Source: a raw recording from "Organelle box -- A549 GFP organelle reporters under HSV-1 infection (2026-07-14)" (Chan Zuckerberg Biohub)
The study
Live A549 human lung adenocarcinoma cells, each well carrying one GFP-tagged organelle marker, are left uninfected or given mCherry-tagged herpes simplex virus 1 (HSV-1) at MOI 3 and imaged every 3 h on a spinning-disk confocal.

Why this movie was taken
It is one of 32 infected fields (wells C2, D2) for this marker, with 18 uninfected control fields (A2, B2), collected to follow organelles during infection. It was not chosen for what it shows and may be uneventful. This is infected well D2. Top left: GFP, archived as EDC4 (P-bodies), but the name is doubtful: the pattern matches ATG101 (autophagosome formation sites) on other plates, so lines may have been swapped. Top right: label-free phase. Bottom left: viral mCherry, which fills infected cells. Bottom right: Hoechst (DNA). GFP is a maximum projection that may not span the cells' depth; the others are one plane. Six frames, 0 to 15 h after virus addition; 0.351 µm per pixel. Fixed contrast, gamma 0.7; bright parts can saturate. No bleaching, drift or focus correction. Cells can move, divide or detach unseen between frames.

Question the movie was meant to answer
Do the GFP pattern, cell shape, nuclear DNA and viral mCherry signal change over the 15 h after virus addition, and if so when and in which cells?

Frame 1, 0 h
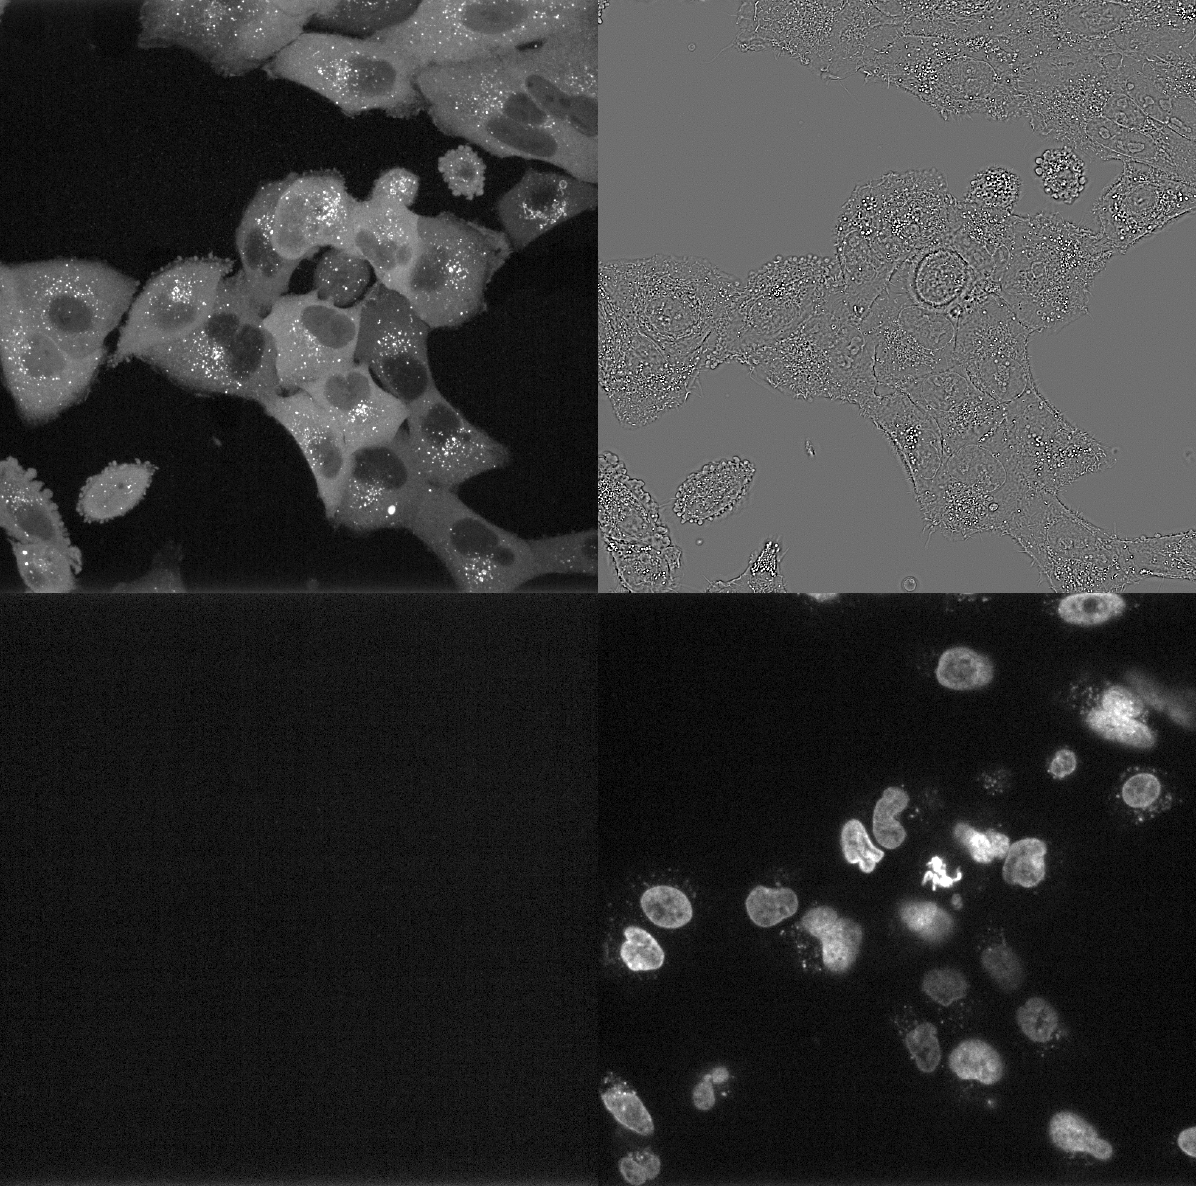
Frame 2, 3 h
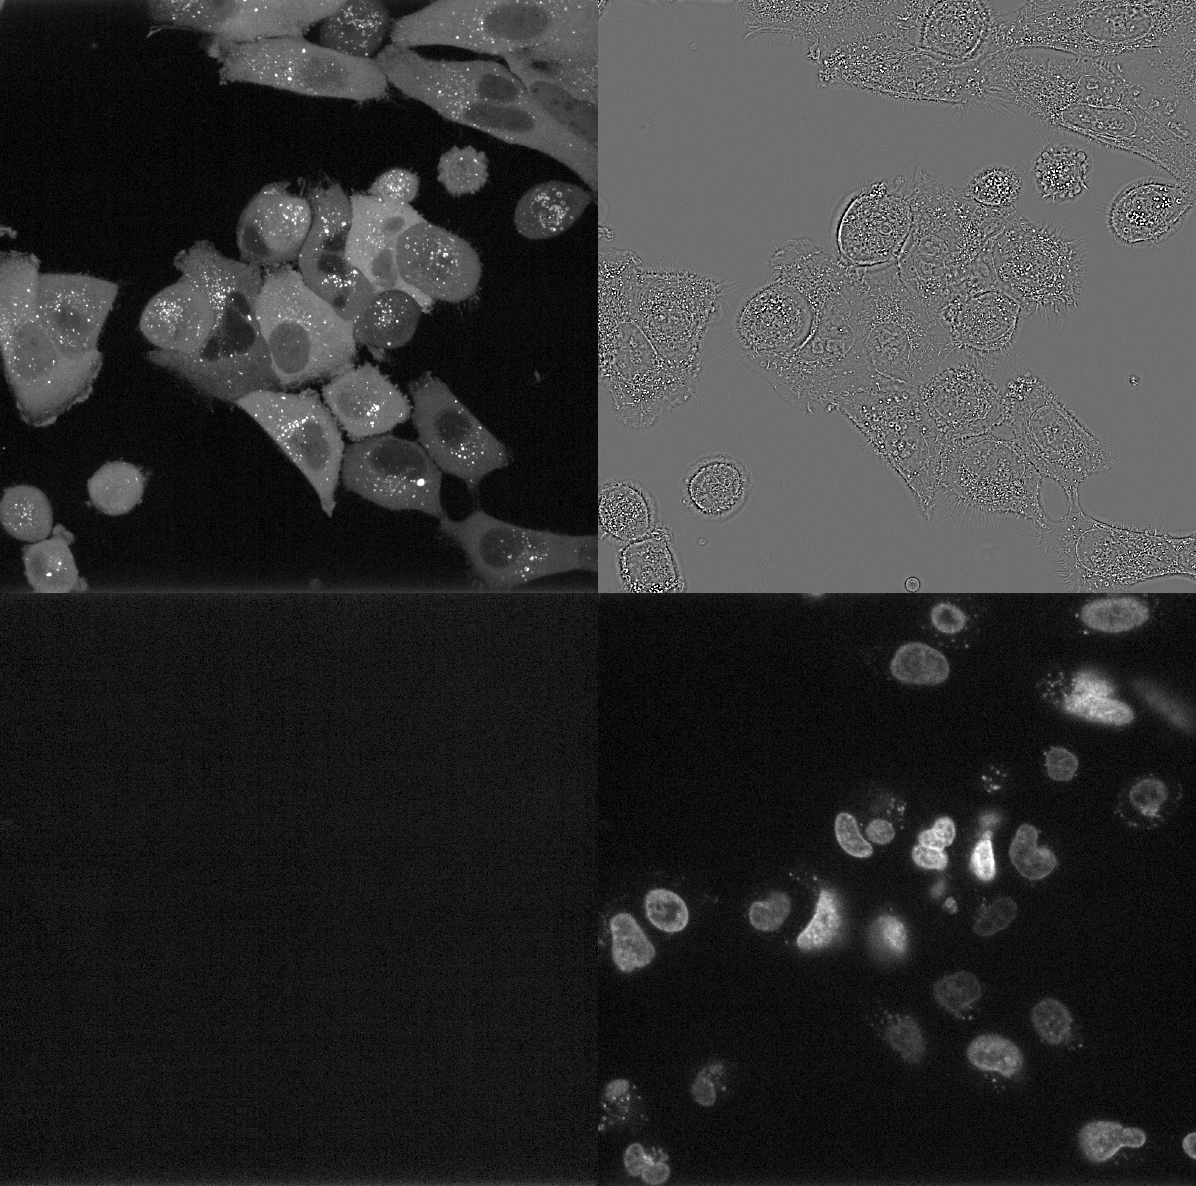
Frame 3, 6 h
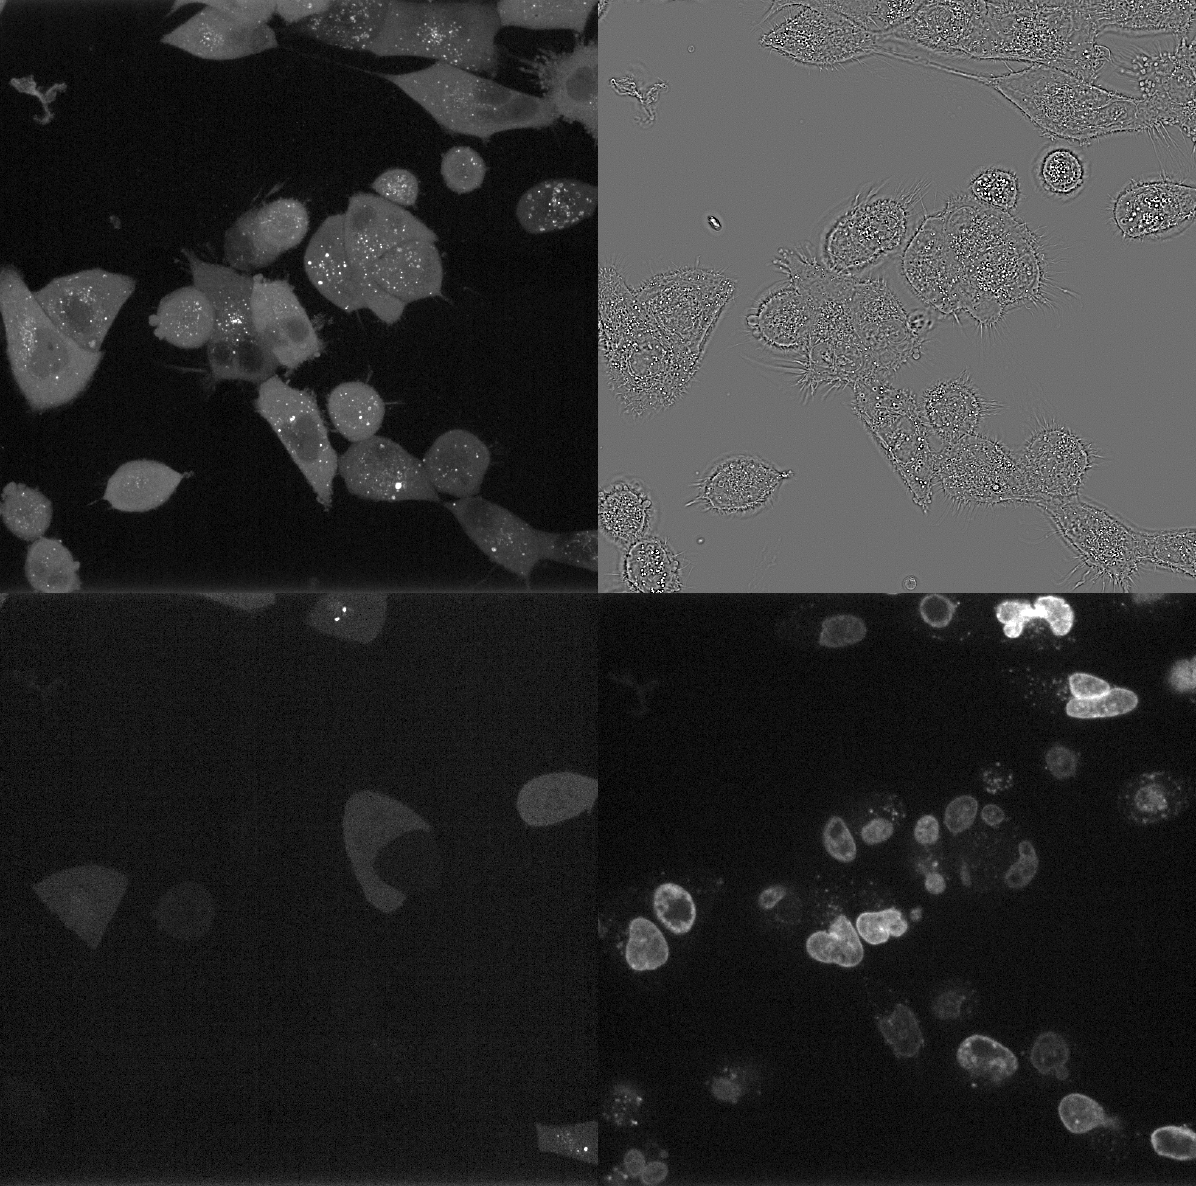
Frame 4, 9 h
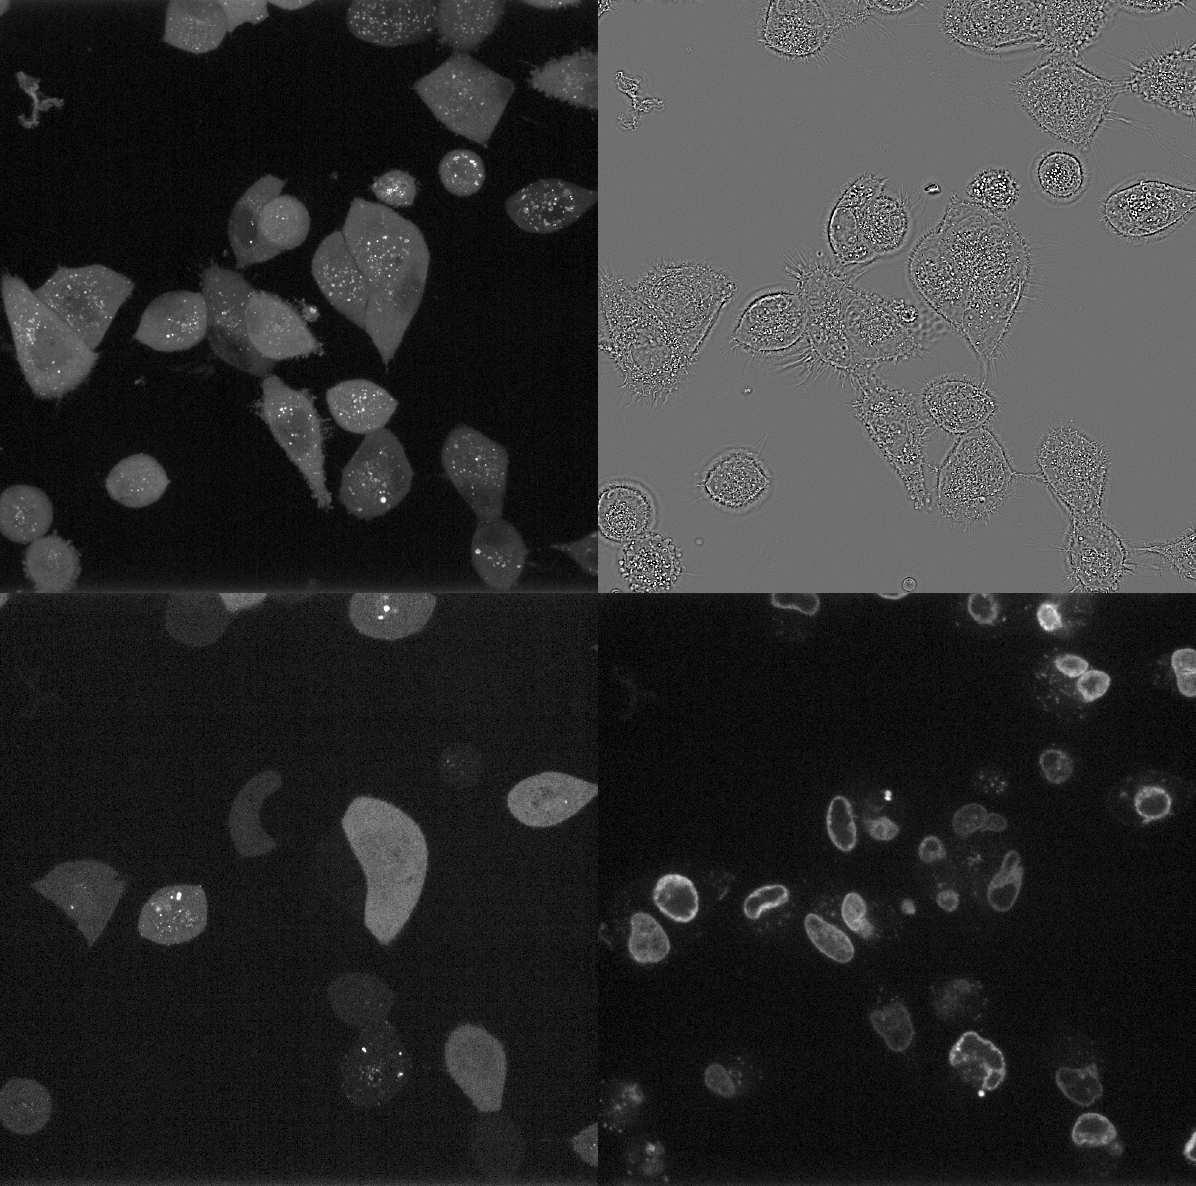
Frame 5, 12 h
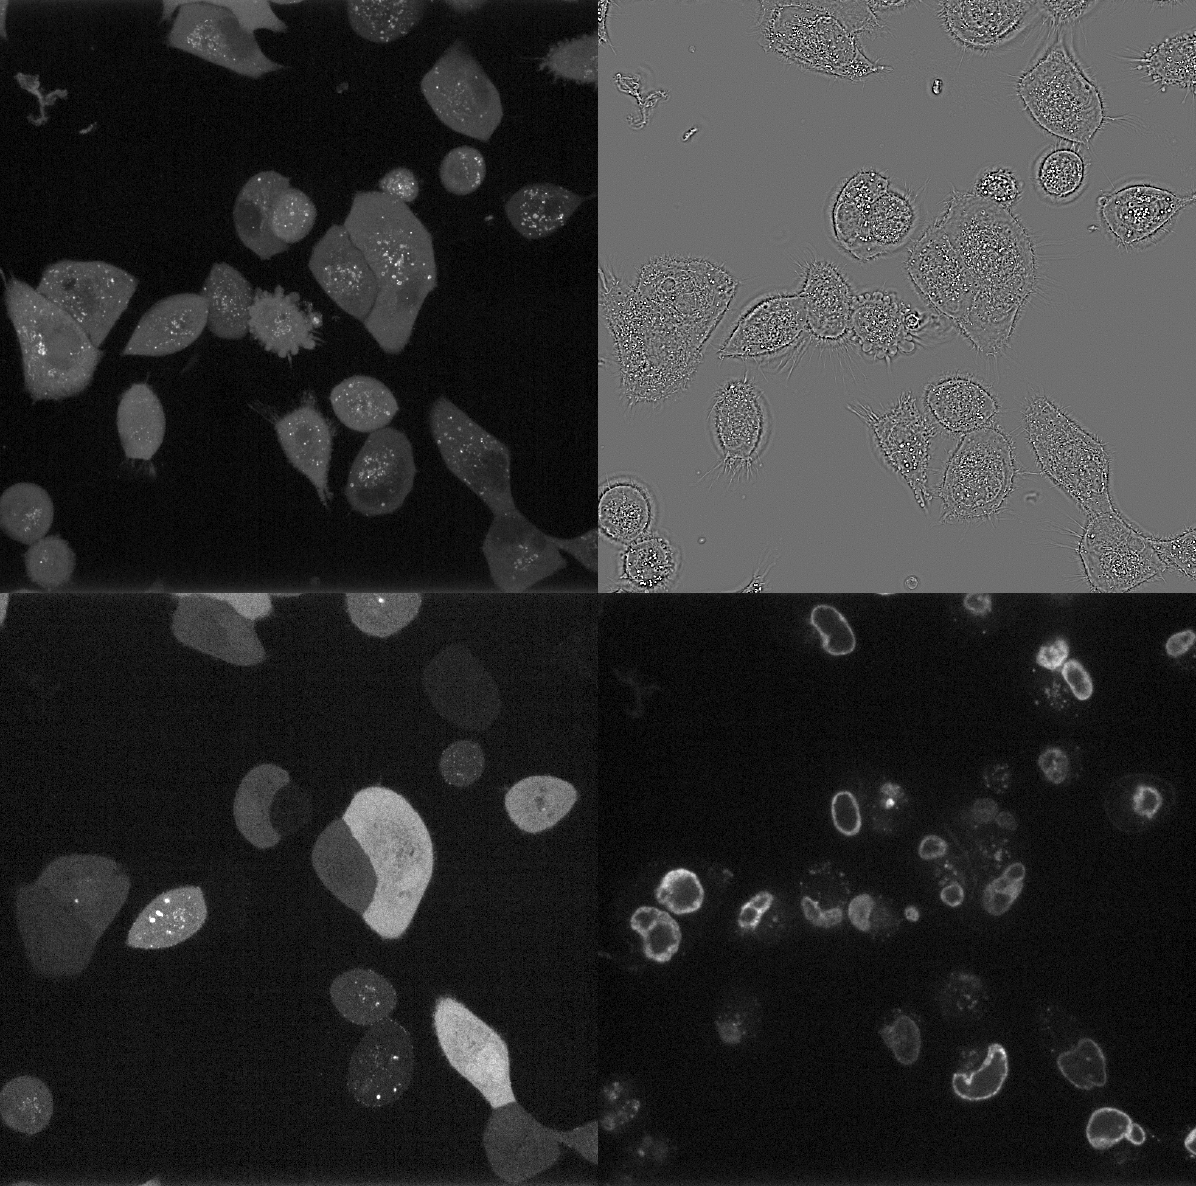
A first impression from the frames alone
Two unequally infected neighbours apparently become one cell, while the next border stays intact. Seen: at 6 h a sharp mCherry step separates a positive crescent from the dim cell in its concavity. At 9 h one evenly filled cell covers both territories, with the border gone in mCherry and GFP. A third cell beside it keeps a sharp border to 15 h, even after becoming clearly positive. Known: HSV-1 entry glycoproteins can fuse cells, but most strains cause limited fusion. Inference: fusion, possibly selective and early in reporter expression. Alternatives are regression of an incomplete division (a mitotic cell lay nearby at 0 h), engulfment, or one cell sliding over the other; the merging fell between frames.

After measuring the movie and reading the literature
Two herpes-infected neighbours merged; most touching borders held
In one infected field, a cell making the virus's red reporter and a nearly dark neighbour became one evenly red cell holding all their nuclei between 6 and 9 hours, while the five other contacts followed there kept their borders.

What could not be tested comes first. Nothing here shows that the virus caused the merger: there is no glycoprotein block, z-stack, strain name or fine time-lapse, and only two uninfected fields were examined, mostly by eye. What is seen is a merger of two cells in an infected field, with one clear repeat in one of three other infected movies.

At 6 h three cells touch: a crescent with two nuclei making viral mCherry, a nearly dark cell with one lobed nucleus in its concavity, and a multinucleate cell on the left. mCherry is 95-98 in the crescent, 43-45 in the dim cell and 32-34 in background, with a sharp step also marked by GFP. At 9 h the old territories read 301, 297 and 309. Both borders are gone, all three nuclei lie in one red area to 15 h, and areas roughly add (8,536 to 8,035 px). The left cell keeps its border to 15 h. By eye, 5 of 6 unequal contacts in this field held. That does not show selectivity: rare random fusion would look the same.

Could the imaging have made it? GFP is a projection, so overlap could hide a GFP border. mCherry and Hoechst are single planes, and they show filled territory with both sets of nuclei, so projection is an unlikely cause. Gamma and the assumed black point alter ratios but cannot remove a step. Three-hour sampling hides the event itself. No averaging was used beyond small patches and a narrow profile.

Some measurements go against a simple story. The dim cell was already slightly positive at 6 h. The GFP gap had narrowed before the mCherry step vanished. The merged cell is about 11% uneven at 12 h. One C_2_2 pair shows that similar mCherry can arise with the GFP border kept. Area addition could not be tested in the repeat, and two of four control pairs were unmeasurable.

The clear repeat, in the other infected well (C_2_10), is a positive (66) and a negative cell (28-30) that become one binucleate cell between 9 and 12 h, reading 215-233 with one lower patch of 139. D_2_11 has a probable merger before visible mCherry; C_2_2 has none clear. In two measurable control pairs the GFP difference persisted.

HSV-1 fusion is well known. The nearest paper opened, PMC5962101, measures it in other cells with drugs or mutants and already discusses partner preference; PMC12499918 reports fusion around entry by gK mutants. What remains new is a live record of single A549 pairs. Its practical use is a warning that some "cells" in these fields may be syncytia.

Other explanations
- Overlap or sliding, about 5%. For: cells here do wrap and pile up. Against: mCherry and Hoechst are single planes, the dim cell's nucleus stays in the red area, and no displaced cell is found.
- Independent mCherry expression reaching the same level, about 3%. For: the dim cell was faintly positive at 6 h; one C_2_2 pair comes to similar mCherry at 18 h with its GFP border kept. Against: here the GFP border is lost as well and three territories agree within 5% at 9 h.
- Regressed division, about 1%. Against: unequal GFP (407 vs 263 at 0 h) and separate interphase nuclei; the mitotic cell appears to become the left neighbour.
- Engulfment, about 1%. Against: no inner boundary, even cytoplasm.
- Real fusion but spontaneous, or from culture stress, about 20% as the cause. For: multinucleate cells exist in controls and at 0 h, and infected fields contract and pile up. Against: no clear merger seen in 2 control movies of 7 frames; two unequal pairs stayed unequal (136/244 to 103/212 over 12 h; 174/244 to 127/208 over 15 h). Control borders between equal-GFP cells are largely unreadable, and controls lack mCherry, so detection there is weaker.

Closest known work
- PMC5962101 (opened, passages), nearest: HSV-1 cell fusion in Vero and BHK21 cells, scored mostly at 12-18 h. Wild-type strains fuse cells massively with salubrinal; gKsyn or drug-treated infected cells prefer infected partners, gBsyn prefers uninfected ones. Same: HSV-1 fusion, MOI 3 used, partner preference. Differs: endpoint, drug or mutant virus, no A549 in the passages read.
- PMC12499918 (opened, passages): gK mutants form syncytia around entry in Vero without genome replication. Relevant to the D_2_11 candidate before visible reporter. Differs: Vero, identified mutants.
- PMC8472851 (opened, passages): review; surface glycoproteins mediate cell-to-cell fusion, and gB-tail and gK mutations increase it.
- Not opened (abstracts only): PMC10892784 and PMC1779275 (strain ANG), PMC3131258 and PMC2453120 (fusogenic oncolytic HSV-1), PMC13556964 (review of syncytium-forming HSV-1).
Left as new: only a live before-and-after record of individual A549 pairs with unequal viral reporter. The phenomenon is not new.

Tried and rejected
- GFP equalisation as a fusion clock: gap narrowed 3-6 h (429 vs 237 to 208-244 vs 194-201). Rejected: the bright cell halved, the dim one did not gain, GFP is a projection, and the mCherry step was still there.
- Equal mCherry alone as a criterion: rejected because of the C_2_2 pair with its GFP border kept.
- D_2_11 upper pair as a fusion: rejected; sharp mCherry border at 9-15 h.
- Large multinucleate C_2_10 cell: not counted; multinucleate from the first frames viewed.
- Area sum for C_2_10: failed; watershed leaked at 9 h (609 px and 39,581 px regions). Not usable.
- Fixed-patch GFP in 4 control pairs: 2 gave steady differences; in 2 (one in each control) cells moved under the patches and values swapped or jumped, so they tell nothing.
- Fusion rate: not computed; events were found by eye in few, possibly overlapping fields.

